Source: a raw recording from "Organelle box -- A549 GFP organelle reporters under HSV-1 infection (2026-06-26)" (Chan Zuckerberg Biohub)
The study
Live A549 human lung adenocarcinoma cells, each well carrying one GFP-tagged organelle marker, are filmed uninfected or with mCherry-tagged herpes simplex virus 1 (HSV-1) added at MOI 3. The collection lets organelle markers be compared with and without infection.

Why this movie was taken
It is one of 32 fields of infected wells (B6, C6) with this marker, here well C6; 9 uninfected fields (well A6) are the control. Nobody chose it for what it shows. Top left: GFP-tagged CLTA, a marker for clathrin-coated vesicles, as a maximum projection that may not span the cells' whole depth. Top right: label-free phase, one plane. Bottom left: the virus's mCherry, which fills infected cells, one plane. Bottom right: Hoechst (DNA), one plane. Spinning-disk confocal, 0.352 µm per pixel, 7 frames at 0, 3, 6, 9, 12, 15 and 18 h after virus was added. Contrast is fixed, with gamma 0.7; the brightest parts can saturate. Bleaching, drift and focus are uncorrected. Cells can move, divide or detach unseen between frames. Fields of one well may overlap and are not independent replicates.

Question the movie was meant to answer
Do the CLTA signal, cell shape, nuclei and viral mCherry change over 18 h after virus is added, and if so when and in which cells?

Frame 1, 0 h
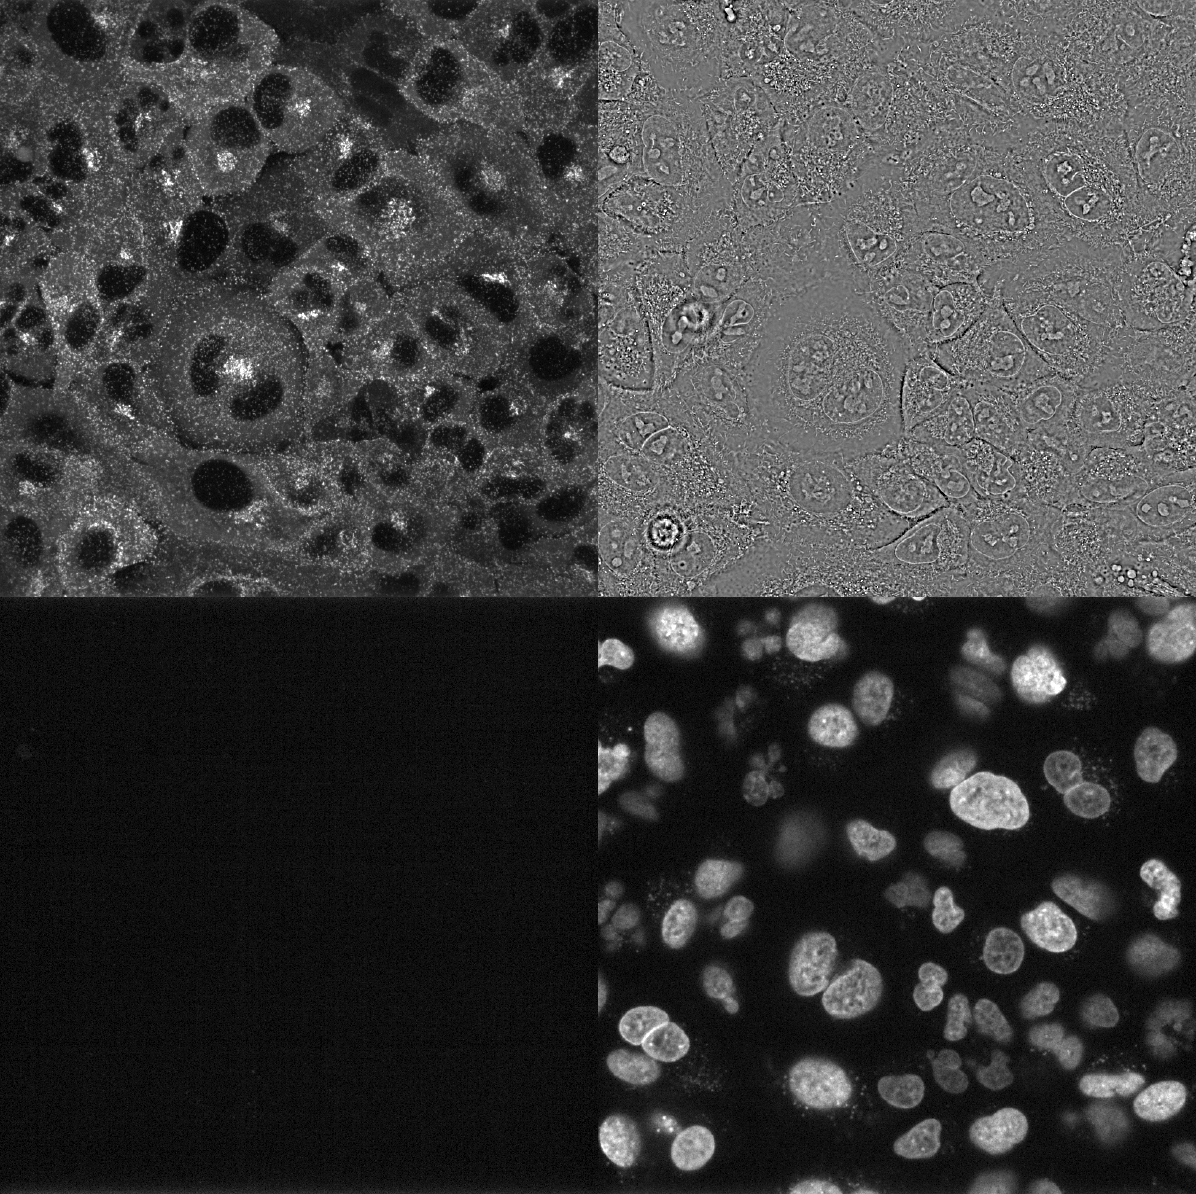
These A549 epithelial cells carry GFP on clathrin light chain A, a subunit of the coat that bends membrane into vesicles. In cells generally, clathrin cycles between a cytosolic pool and coats that bud at the plasma membrane, on endosomes and at the trans-Golgi network. Both pools show here: a diffuse haze with scattered puncta, probably coated pits and vesicles, and dense clusters beside nuclei, probably trans-Golgi and endosomal coats. The nuclei exclude most of the haze.

HSV-1 should engage this system at both ends of its cycle. In other work it enters by membrane fusion or endocytosis, depending on cell type, replicates its DNA in the nucleus, and acquires its final envelope from trans-Golgi or endosomal membranes. The experiment asks whether infection redistributes clathrin as nuclei and cell shape change.

At 0 h no cell has detectable viral mCherry, as expected before viral genes are expressed; this does not show whether virions have bound or entered. The cells form a flat, nearly confluent sheet with clear nucleoli, and only a couple are rounded. Nuclear size varies widely, and many cells have paired, lobed or fragmented nuclei, including a giant binucleate cell with its clathrin cluster between the nuclei. These abnormalities therefore precede viral expression and cannot later be credited to it.

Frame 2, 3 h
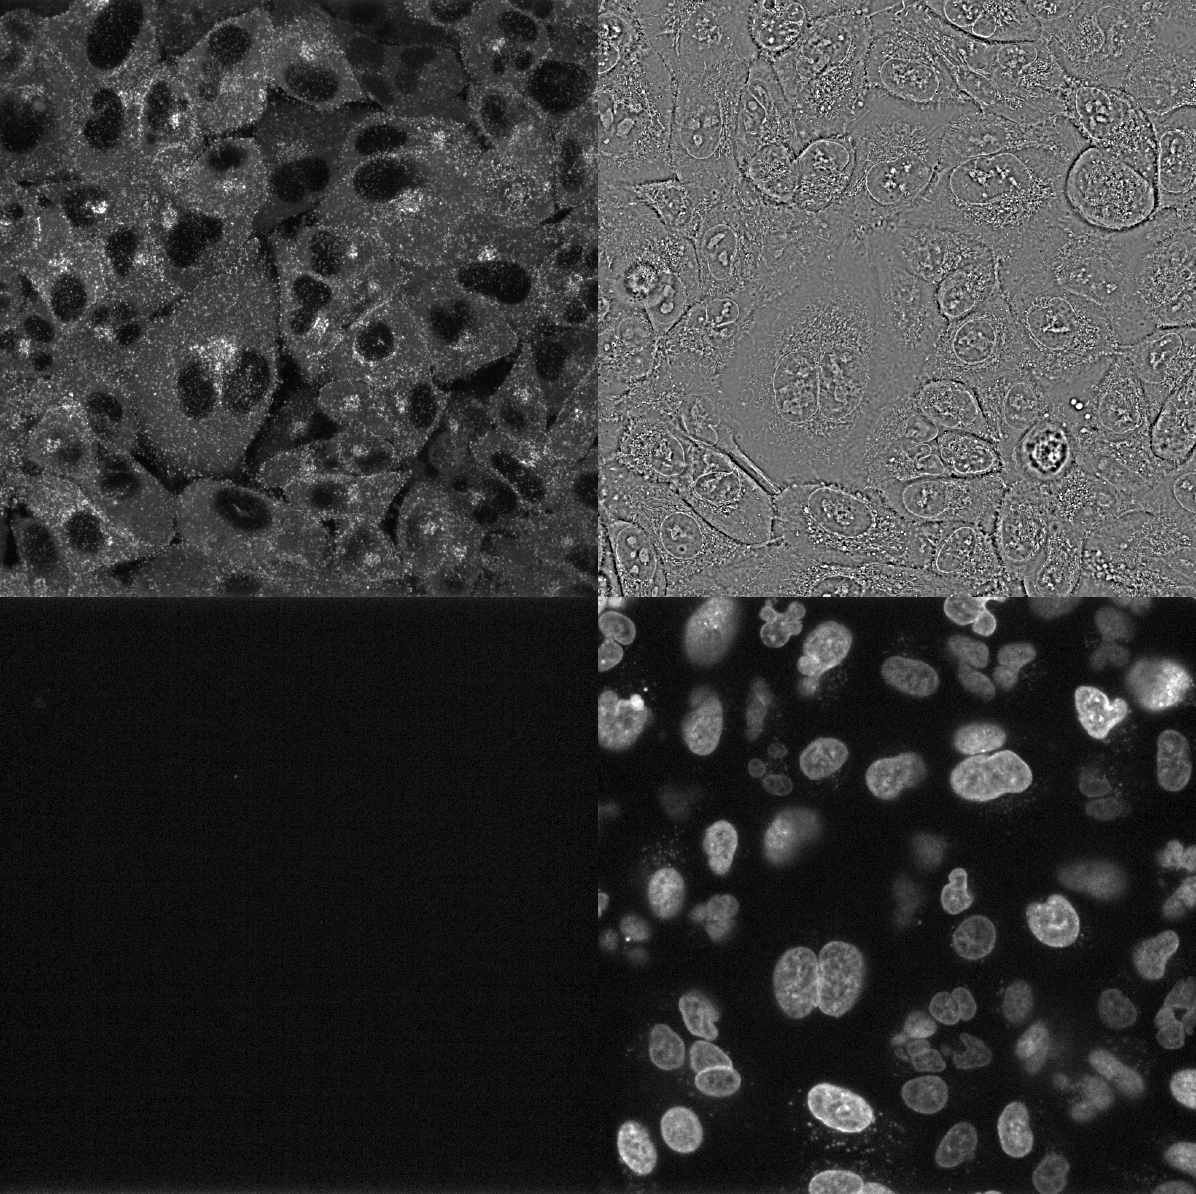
The infection is still silent in the viral channel: no cell has detectable mCherry at 3 h. In other work HSV-1 starts transcribing its immediate-early genes within the first hours, so capsids may already be at nuclei with too little mCherry made to see, but nothing here tests that.

The cells have rearranged. Many now have sharper phase edges, and dark clefts separate some neighbours in the CLTA channel, notably along the giant binucleate cell, which has gone from round to angular. Some margins have probably pulled in or thickened, through ordinary motility, early infection or handling; focus may also sharpen edges. The giant cell's nuclei now press together, and its clathrin cluster has moved from between them to one side, looser and dimmer, probably as the trans-Golgi and endosomes follow the nuclei.

Elsewhere, juxtanuclear clusters and scattered puncta persist, so clathrin shows no sheet-wide redistribution. Nuclei keep textured chromatin and varied shapes, and only a couple of cells are strongly rounded, as before.

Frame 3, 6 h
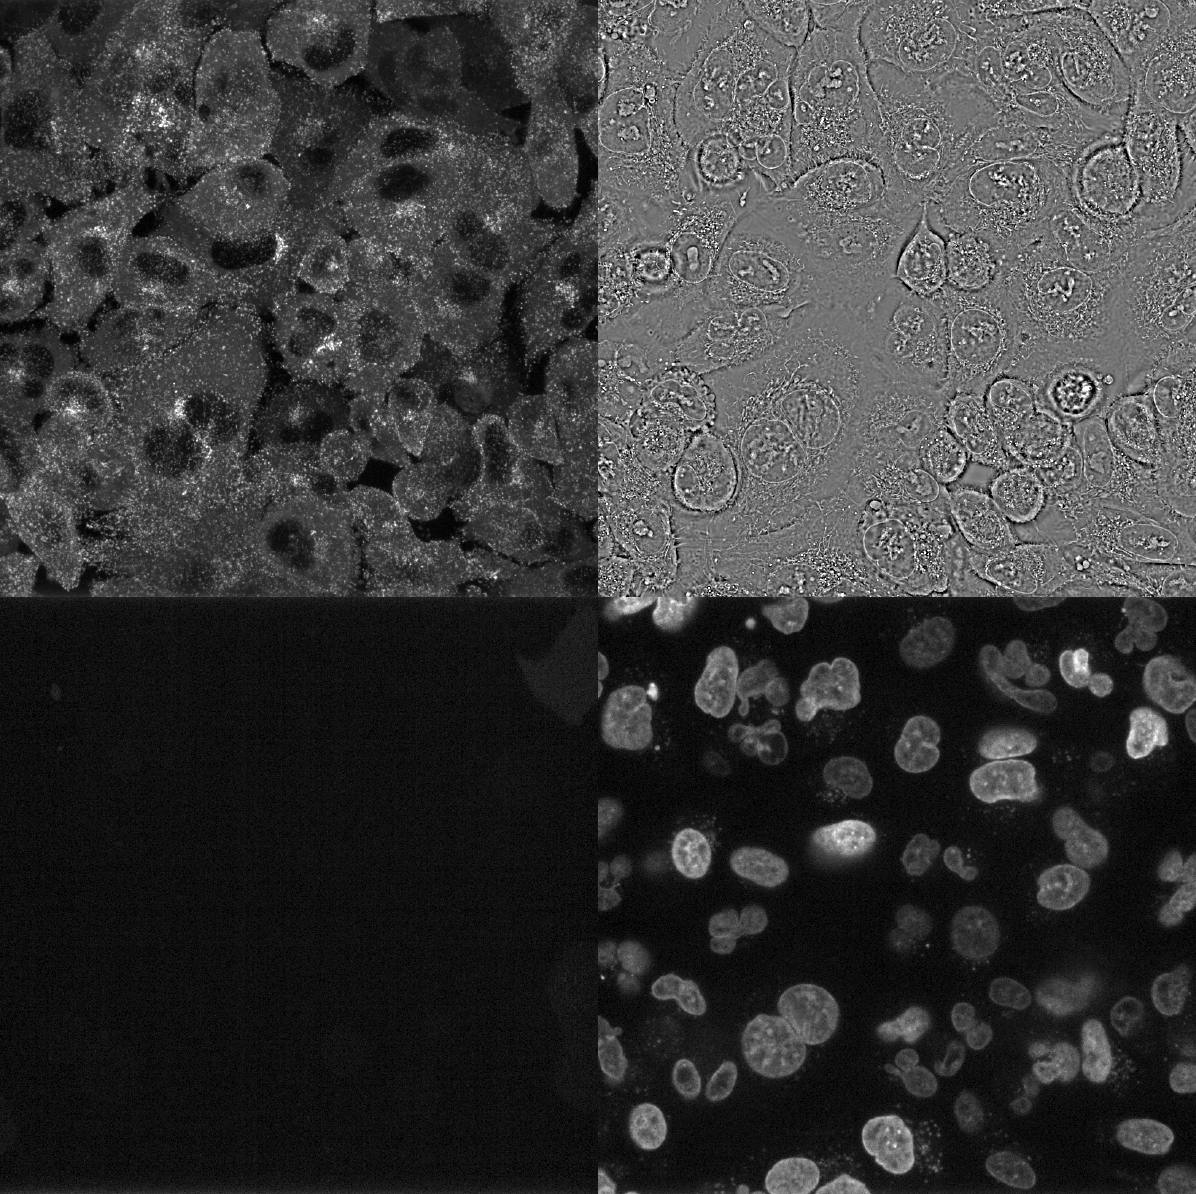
Infection has now become detectable: three cells lie clearly above background in viral mCherry, the brightest at the upper right edge and the others at the right and left margins, and several rounded cells are barely above it. So a scattered minority has crossed the reporter's detection threshold between 3 and 6 h. In other work mCherry onset differs by more than 3 h between cells of one HSV-1 infection (PMC5671993), so unlabelled neighbours may be infected at an earlier stage or not infected at all.

Cell shape changes more widely than mCherry. Several cells have rounded and thickened, especially a cluster right of the giant cell, and small dark gaps open between neighbours, still only about 2% of the field. Uninfected fields at the same time were still spreading and closing their gaps, which makes an early viral effect on adhesion or contraction more likely, but they were sparser, so crowding or handling stress in this well is not excluded.

Clathrin keeps its puncta and juxtanuclear clusters, including near the brightest mCherry-positive cell. The giant cell's nuclei have rounded and turned, and its clathrin now gathers in the notches on both sides of their contact, probably repositioning with them. Most nuclei keep textured chromatin, with no sheet-wide pushing of DNA to the rim.

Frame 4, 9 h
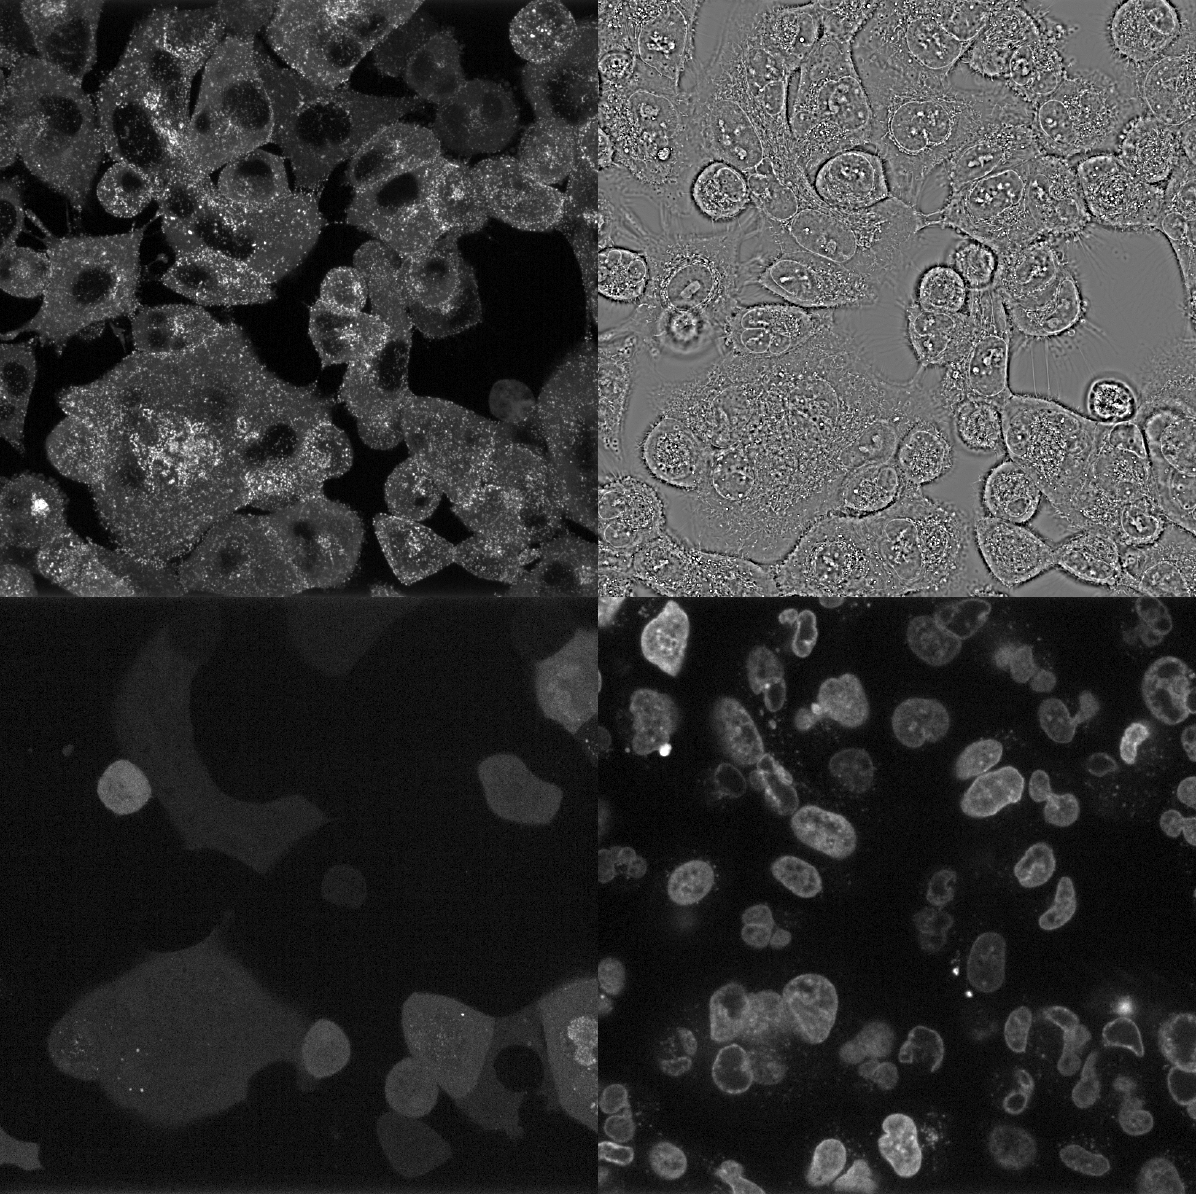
Infection now spreads through the reporter: at least 15 cells, covering roughly two-fifths of the cell area, contain mCherry, from dim to bright, so cells are probably at different stages or received different doses. One bright cell at the right edge already concentrates mCherry over its hollow nuclei, about twice its cytoplasmic level, and small mCherry puncta dot the giant cell's outline.

Several mCherry-positive cells have hollow nuclei with Hoechst confined to a rim or crescent, unlike the textured chromatin before. In other work, expanding HSV-1 replication compartments push host chromatin outward (PMC6832731), and that probably happens here.

Multinucleate outlines now appear. The giant cell is mCherry-positive with more nuclei inside it than its original two, and a curved cell holds a row of large nuclei in one even, dim mCherry field where separate nuclei lay at 6 h. Fusion with neighbours could explain both, but so could overlapping cells. The giant cell's clathrin has spread from notches beside the nuclei into a broad central field of coarse puncta, probably dispersed trans-Golgi and endosomal membranes, though rearranged nuclei could also spread them.

The sheet has opened wide gaps, from about 2% to 16% of the field, with retraction fibres trailing from some margins. Some mCherry-negative cells have retracted too, so visible mCherry is not required. Uninfected fields filled their gaps over the same hours, so infection of the well is the likelier cause than time in culture.

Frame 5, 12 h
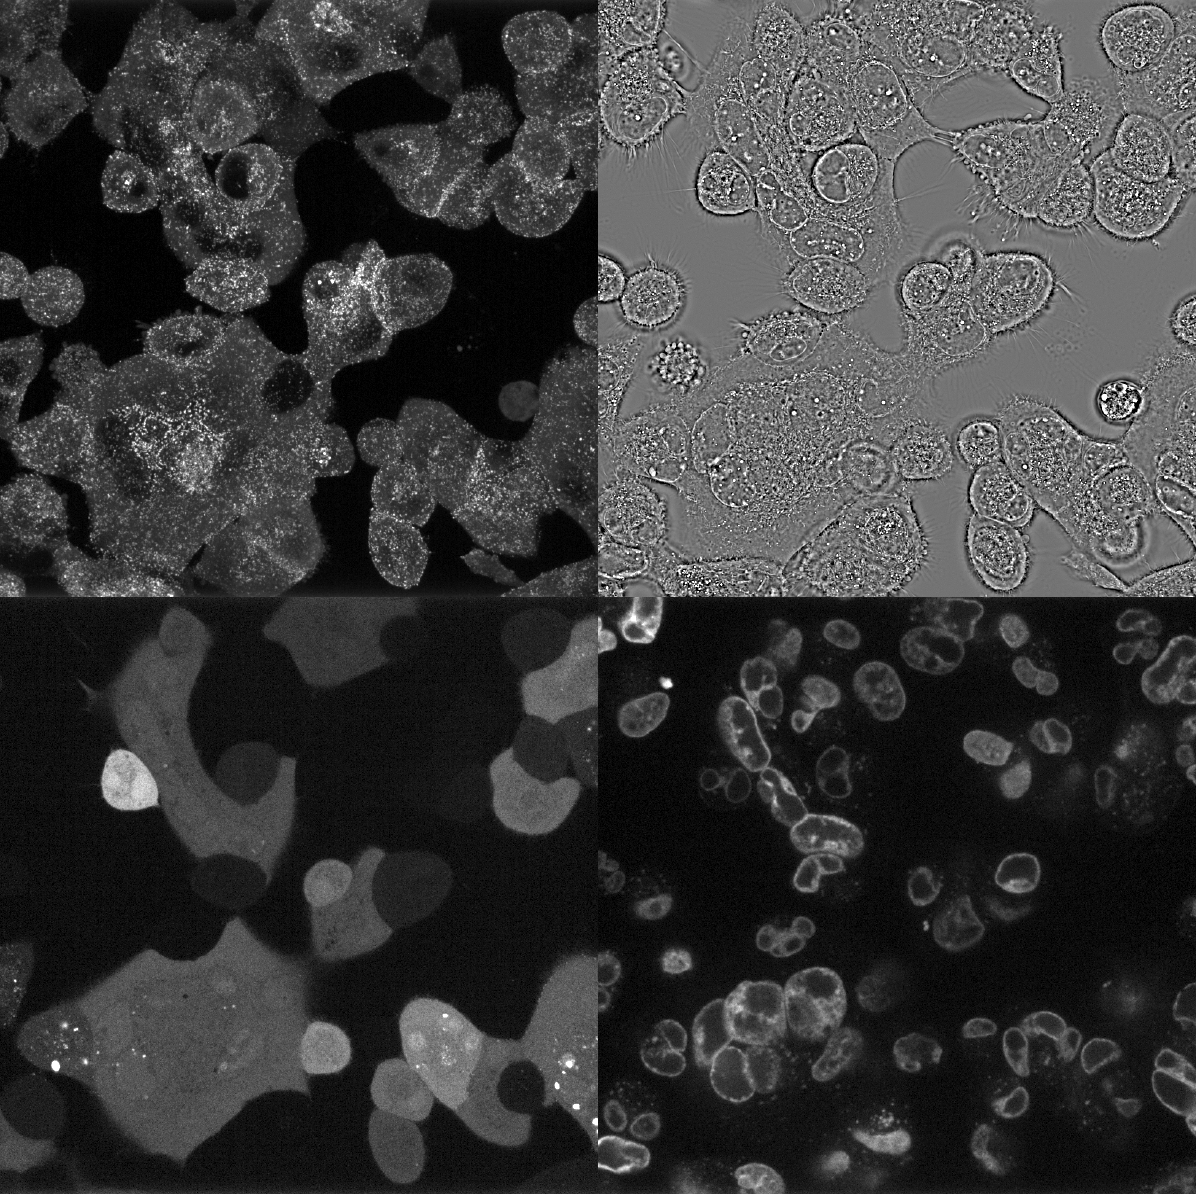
Viral gene expression has accelerated: mCherry brightens in nearly every cell already positive, and dim signal now fills many neighbours. Host chromatin follows, with many nuclei now showing Hoechst at rims or in strands around dark interiors, probably enlarging replication compartments. Some cells with dim mCherry have hollow nuclei too, so reporter brightness is a poor guide to nuclear stage.

The giant cell's outline holds at least five altered nuclei in one even mCherry field, and the curved cell's row of nuclei has hollowed together. Shared cytoplasm, probably by fusion, fits both better than before, although cells of different brightness beside the giant cell remain separate. Bright mCherry puncta have multiplied, and a bright cell to the giant cell's lower right now holds about 1.4 times more mCherry in its nuclei than in its cytoplasm; what the puncta are is unknown.

Clathrin remains punctate. In the giant cell its coarse central field now lies among the nuclei, while many other cells show scattered puncta rather than a compact cluster; rounding complicates that comparison. Gaps have widened to about 28% of the field and more cells have rounded. One mCherry-negative cell remains, as at 9 h, a granular ball with diffuse CLTA and no clear puncta, and is probably dying.

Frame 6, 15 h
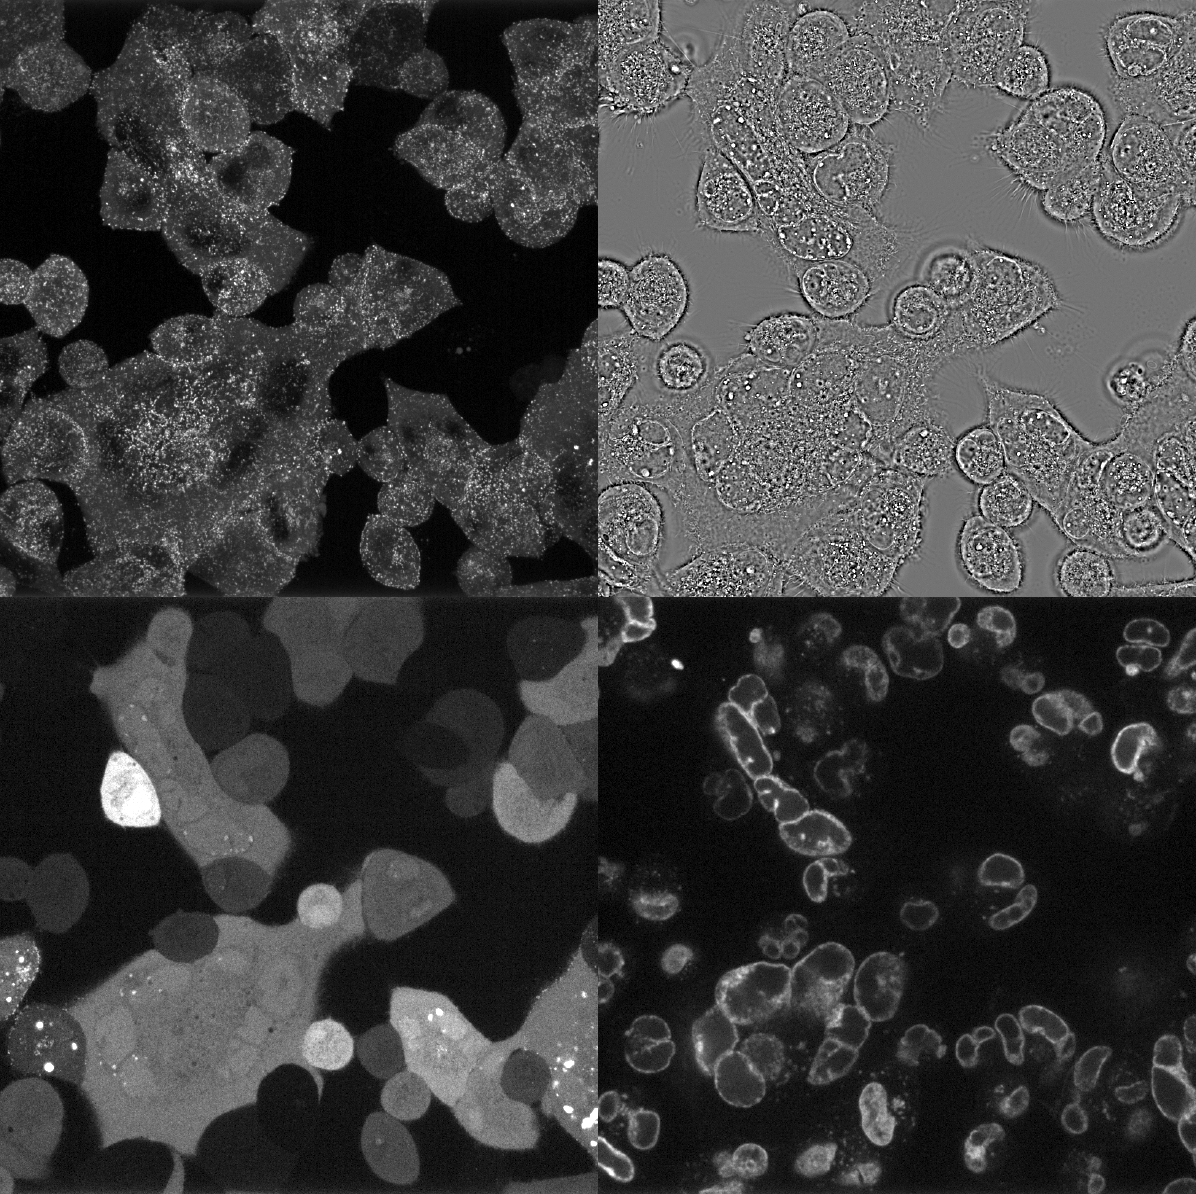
Infected cells appear to be merging further into syncytia. An mCherry-positive neighbour above and beside the giant cell, set off from it by a thin mCherry gap at 12 h, now forms a continuous arm of the giant cell, as expected if their cytoplasm has mixed. The two were already within about 15% in brightness, so the lost boundary is stronger evidence than the matched level. In other work viral glycoproteins drive such fusion (PMC10144430). A dimmer cell at the far end keeps a sharp brightness boundary, so contact alone has not mixed them.

Inside, about eight nuclei, most of them hollowed, ring a central field of clathrin puncta, which probably marks pooled, fragmented trans-Golgi and endosomal membranes. The merged neighbour's dense clathrin cluster has loosened into scattered puncta.

Viral expression keeps rising: bright cells intensify, one near saturation, while many more become dimly positive. The curved cell's four large nuclei now have thin Hoechst rims, suggesting chromatin is still being pushed outward. mCherry now also exceeds the cytoplasmic level in the nuclei of the dimmer far-end cell.

The granular body has shrunk and lost nearly all its CLTA haze, as expected when a dead cell's membrane leaks, whereas a blebbing mCherry-negative cell has become smooth and round, so blebbing alone need not mean death.

